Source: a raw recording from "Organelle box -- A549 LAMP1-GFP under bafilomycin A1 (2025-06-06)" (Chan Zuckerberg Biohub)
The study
Live, uninfected A549 human lung adenocarcinoma cells, endogenously GFP-tagged at LAMP1 (lysosome marker), were given bafilomycin A1 (5 or 50 nM), which blocks lysosomal acidification, or the vehicle DMSO, about 3 h or 20 h before imaging began. There are six conditions, nine fields each.

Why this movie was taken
It belongs to a collection comparing drug dose and time after treatment; nobody chose it for what it shows. Here the cells got 50 nM bafilomycin A1 3 h before the first frame. Four panels of one field: top left, LAMP1-GFP; top right, brightfield, one plane; bottom left, nuclear stain; bottom right, merge with GFP green and nuclei magenta. Spinning-disk confocal, 0.349 µm per pixel. Only 4 frames, at 3, 4.65, 5.65 and 6.65 h after treatment, so cells can move, divide or detach unseen between them. GFP is a maximum projection that may not span the whole cell depth. Fluorescence is reduced in size, shown at gamma 0.7 with fixed contrast; the brightest parts can saturate. Bleaching, drift and focus are uncorrected.

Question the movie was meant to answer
Between 3 and 6.65 h after 50 nM bafilomycin A1, do the LAMP1-GFP signal, the nuclei or the cells' appearance change, and if so how?

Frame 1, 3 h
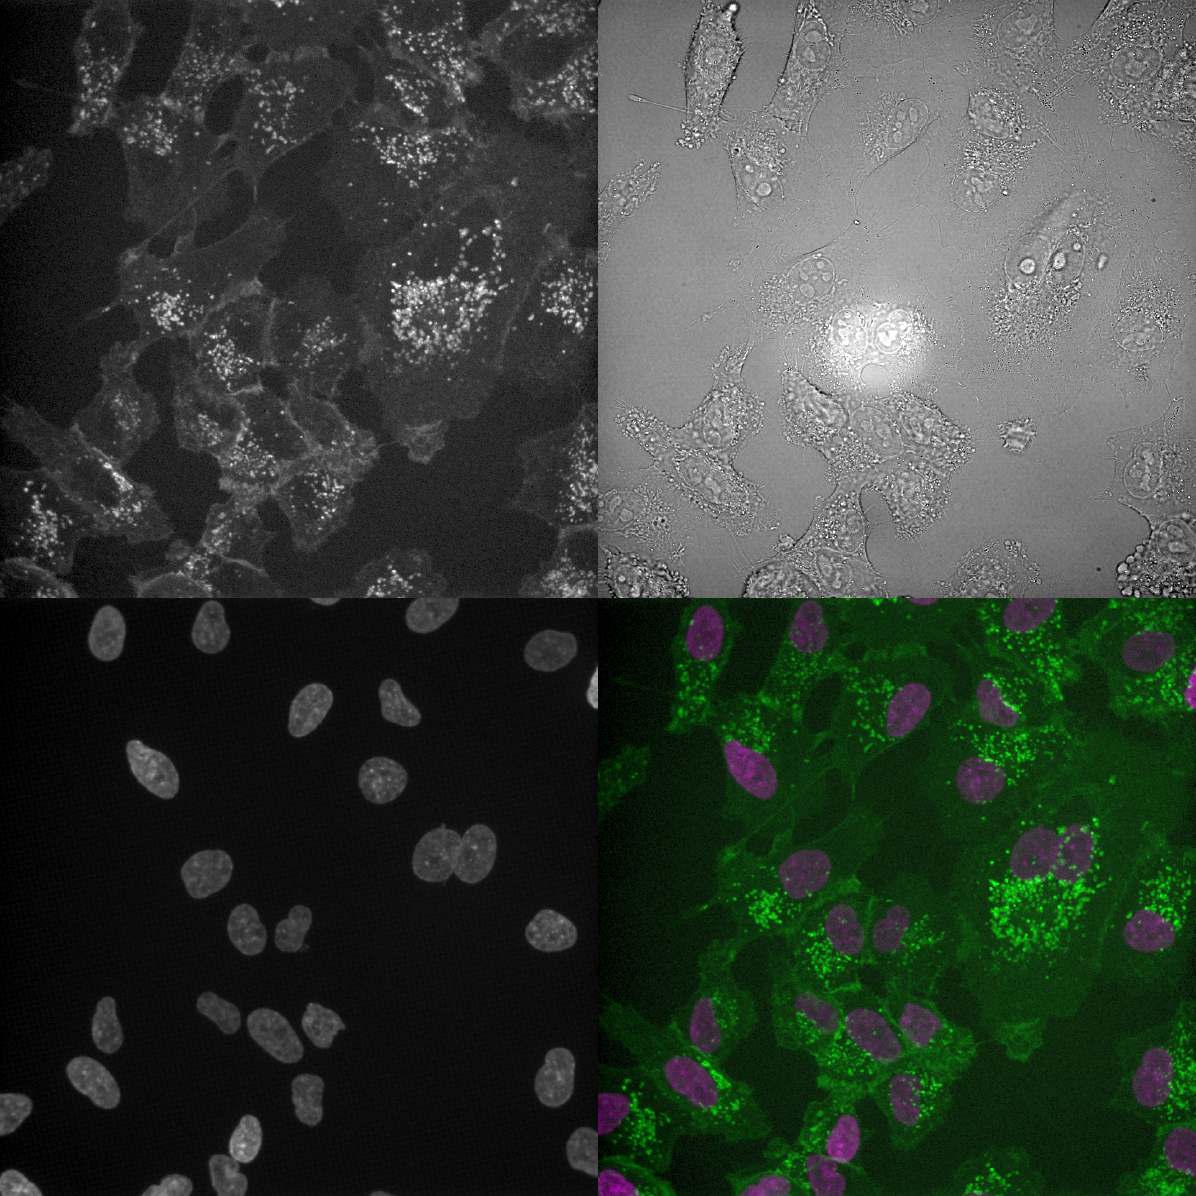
These A549 cells are flat, adherent lung carcinoma cells, and GFP on their own LAMP1 reports the membranes of lysosomes and late endosomes. Normally the V-ATPase pumps protons into these compartments, so acid hydrolases can digest endocytosed and autophagic cargo, while motors carry them along microtubules between the periphery and the perinuclear region. Bafilomycin A1 blocks that pump. In other work it reduces staining by an acid-seeking lysosome dye in A549 cells (PMC4709927), and in some cells it stalls degradation and swells the compartments, so the movie asks whether lysosome number, size, position or LAMP1 level changes. GFP reports none of the pH directly.

Three hours into treatment, the lysosomes are still discrete puncta, mostly gathered beside the nuclei with some scattered outward, much as in a vehicle field of the same age. A very large cell with two touching nuclei, probably binucleate, packs an especially dense crowd against them. Weaker LAMP1 signal outlines cell edges and processes, consistent with some protein at the plasma membrane. Most cells are spread, with granular cytoplasm and clear nucleoli, but one at the edge of the field already carries a row of large blebs along its margin, so its cortex is contracting locally. The nuclei are interphase, with no obvious mitotic or pyknotic figures, though several are indented or lobed, which may simply reflect this aneuploid line. Without a pre-drug frame, none of these features can be assigned to bafilomycin; this is the baseline for what follows.

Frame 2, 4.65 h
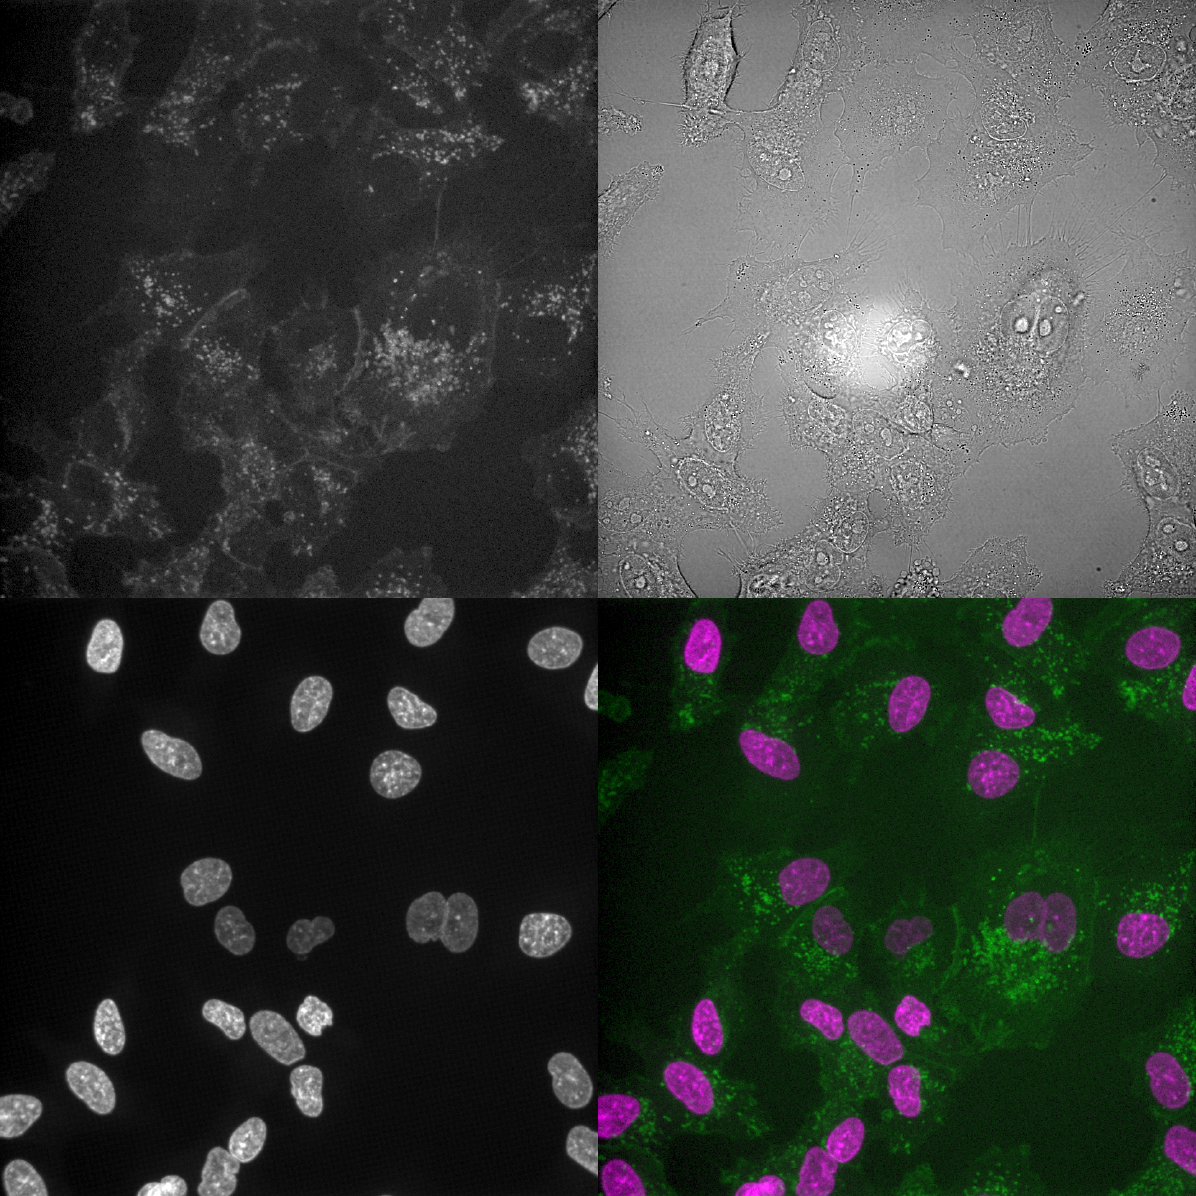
The cells stay attached and motile while their lysosomes dim. LAMP1-GFP puncta are fainter in nearly every cell, and so is the weaker edge signal, yet they remain punctate and mostly juxtanuclear, and they are no wider than at 3 h. Perinuclear signal keeps about two thirds of its starting level. Fields elsewhere, including vehicle, also dim over this interval, but a vehicle field and another field of this same well lose less. Bleaching therefore probably contributes, and the extra loss is particular to this field rather than a plain drug effect; real LAMP1 loss cannot be separated.

Nuclear stain rises more than twofold in most cells, revealing chromatin foci more clearly, while nuclear size and outlines hold. Continued dye uptake probably explains this better than condensation or death. Its pace differs between fields regardless of drug. The binucleate cell and two neighbours gain much less, perhaps through different dye uptake or efflux.

The binucleate cell has shifted about 23 µm, one nuclear length, carrying its lysosomes with it. Fine fibres along the edge it left suggest rear retraction. The cell that was blebbing at the edge of the field now has a smooth margin, so blebbing can be reversed. Thin lamellae spread around many cells, so adhesion and actin remodelling probably continue, although one cell in the central cluster seems to have drawn its edge in around its nucleus. No mitotic figures appear.

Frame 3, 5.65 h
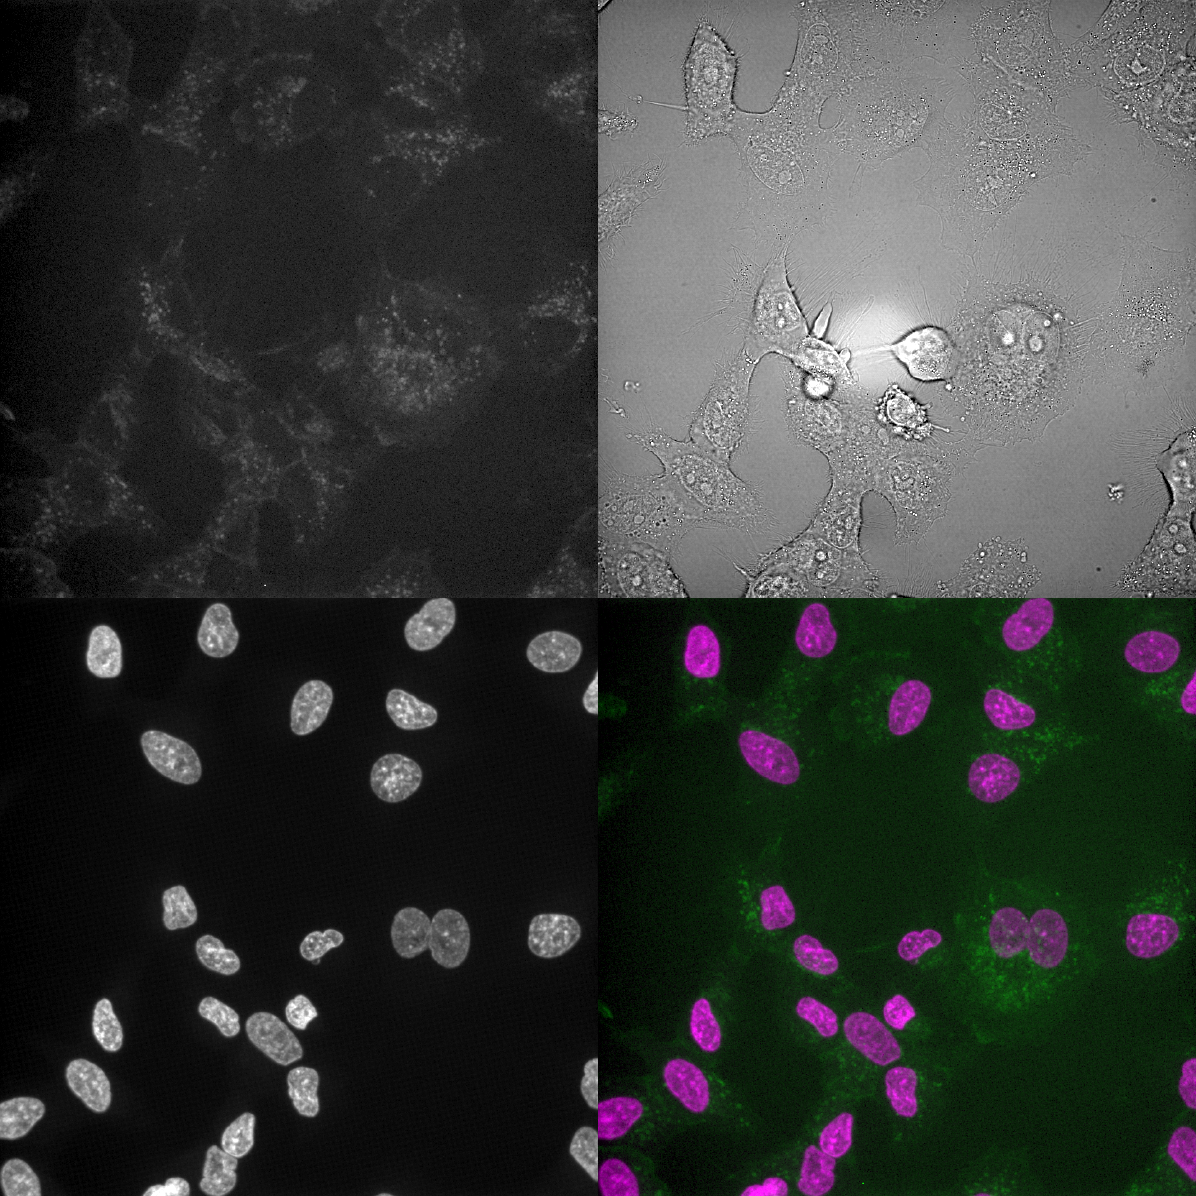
Cells begin to pull in their lamellae and contract, most strongly in a central cluster beside the binucleate cell. One there has rounded up on a long, thin tether that is probably a retraction fibre. A neighbour is compact and blebbed, which suggests strong actomyosin contraction or early death. Neither is mitotic, since both nuclei keep interphase chromatin foci, and neither nucleus has fragmented. A pair of cells at the far edge of the field has also drawn back, leaving a fan of retraction fibres, so contraction is not confined to the centre. Most other cells keep their spread shape.

Three nuclei in the central group that had been dim have caught up in brightness. One shrank by about a third, enough for compaction to explain most of its gain. The other two shrank by only about a tenth while their total stain more than doubled, so delayed dye entry probably explains them better, perhaps as efflux or membrane barrier function weakens. Most other nuclei hold steady, so their staining may be near plateau. The binucleate cell gains a little but stays the dimmest, and its nuclei now touch over a shorter length.

LAMP1-GFP fades further, in contracted and spread cells alike, so contraction does not explain it, and the puncta have not widened. Most cells in another field of this well, under the same drug, remain spread, so bafilomycin alone does not account for the contraction; local conditions or light damage could contribute.

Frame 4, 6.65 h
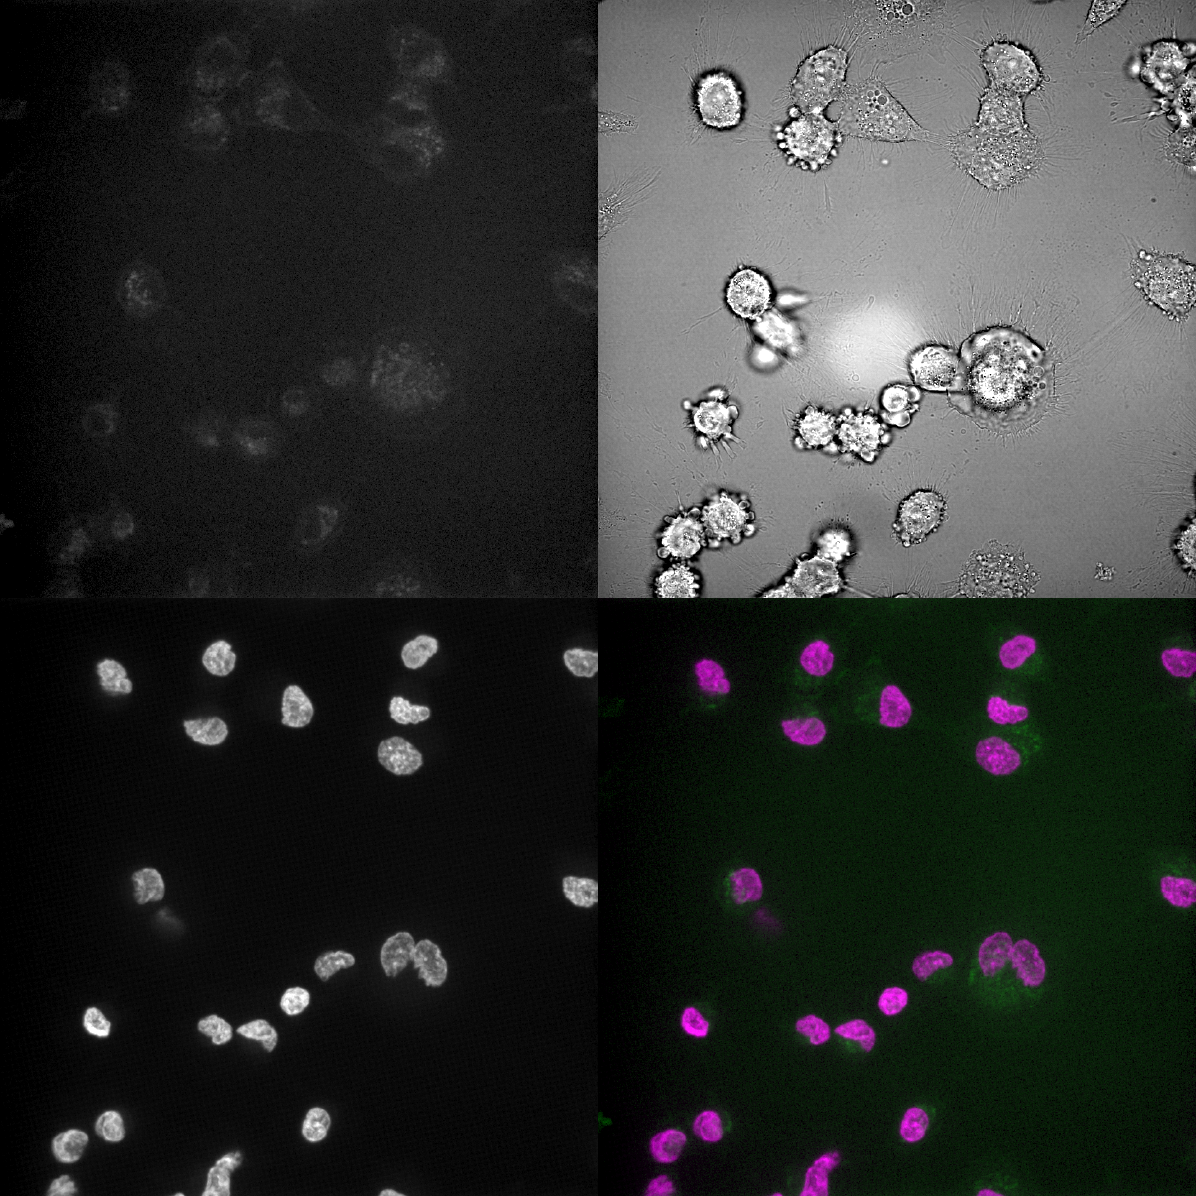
Contraction now involves nearly the whole field. Most cells, including some far from the central cluster, have pulled in their lamellae and rounded up, many blebbing heavily, and retraction fibres mark their former footprints. Even the binucleate cell has drawn its contents into a central mound, with only a thin fringed skirt left around it. This suggests strong cortical actomyosin contraction with failing adhesion, probably severe stress or early death. Another field of this well, under the same drug for the same time, is still mostly spread, while a 20 h vehicle field also contains rounded, blebbing cells. The drug is therefore neither sufficient by itself for this collapse nor required for rounding and blebbing; local conditions or light damage remain possible, alone or acting with the drug.

Nuclei have shrunk from about 220 to 120 µm² in outline and wrinkled, several becoming crescent-shaped, while their mean stain rises only slightly. Loss of cell spreading probably lets nuclei round up and fold, while crowded cytoplasm indents them. Because mean stain barely rises, the shrinkage is weak evidence for chromatin condensation. The binucleate cell's pair is notched beside its lysosomes. No nucleus has clearly fragmented, so apoptosis is not established. One nucleus is blurred, probably because its cell has lifted off the substrate.

LAMP1-GFP is fainter still and drawn into the rounded cell bodies. A few cells, including a still-spread triangular one, now show clear vacuoles up to about 3 µm across, but the dim GFP cannot identify them as swollen lysosomes.

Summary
Lysosomes normally digest cargo inside acid compartments maintained by the V-ATPase, which bafilomycin blocks. LAMP1-GFP reports where their membranes are, not their pH. At 3 h most A549 cells were spread and all were in interphase, with discrete, mostly juxtanuclear lysosomes; one cell was blebbing but had smoothed by the next frame. By 4.65 h LAMP1 signal had dimmed in nearly every cell without changing its basic arrangement, while most nuclei stained more than twice as strongly at unchanged size, probably through continued dye uptake. Most cells still extended lamellae, so adhesion and actin remodelling continued. At 5.65 h a central cluster and a pair at the far edge contracted, one cell rounding on a long tether and another blebbing, and three late-staining nuclei caught up. By 6.65 h contraction had reached most of the field, including the binucleate cell. Many cells rounded and blebbed, leaving retraction fibres, and their nuclei shrank to nearly half their outline area and wrinkled. Strong cortical contraction with failing adhesion probably explains this, as severe stress or early death. No mitosis or clear nuclear fragmentation appeared.

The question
This movie answers partly. All three readouts change. Perinuclear LAMP1-GFP falls at every step, to about 63, 44 and 28% of its 3 h level, and ends drawn into rounded cell bodies, with no detectable widening of the puncta. Nuclear stain rises about threefold, mainly between 3 and 4.65 h; nuclear shrinkage begins locally at 5.65 h and is widespread at 6.65 h. Cell shape follows the same late course.

None of these changes can be assigned to bafilomycin. In a 3 h vehicle field LAMP1 also falls, to about 59%, and nuclear stain more than doubles while nuclei keep nearly their size. A second field of this same well falls to about 54% and stays mostly spread, so the steeper LAMP1 loss and the mass contraction are peculiar to this field. A 20 h vehicle field also holds rounded, blebbing cells. In other work, bafilomycin alone at 200 nM, for much longer, did not kill A549 cells (PMC4709927). Bleaching probably accounts for much of the shared LAMP1 decline. Local conditions or light damage, possibly acting with the drug, could cause the collapse. Only one field was compared for each of these conditions, so a modest drug effect is not excluded.

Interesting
1. This field loses LAMP1 faster than the others and then contracts almost entirely. A heavier light exposure or a local disturbance could link fading and damage. The fixed bright patch in brightfield is an unlikely cause, because it appears in every field compared, and in the second field of this well a cell beside it stays spread. Confidence in a light effect is low. Comparing all nine fields with varied light dose, and areas never exposed, would test it.

2. The probably binucleate cell's nuclei stain weakly through 5.65 h, while two neighbours that were equally dim at 4.65 h take up stain as they contract. Dye efflux that fails in stressed cells could explain this; different chromatin density could also matter. The binucleate cell is still spread at 5.65 h but contracts by 6.65 h, so its large size delays contraction at most. Efflux inhibitors, fixed-cell DNA staining and scoring more binucleate cells would help.

3. Cells respond differently at 6.65 h: some round smoothly, many bleb, and a still-spread triangular cell holds clear vacuoles. Separate stress programmes or stages of one are possible. Blebbing alone is not a death mark here, since a cell blebbing at 3 h had a smooth margin at 4.65 h. The shapes are certain; their meaning is a guess. Frequent imaging with caspase and membrane-integrity reporters, ROCK inhibition, and endosome or macropinosome markers could distinguish them.

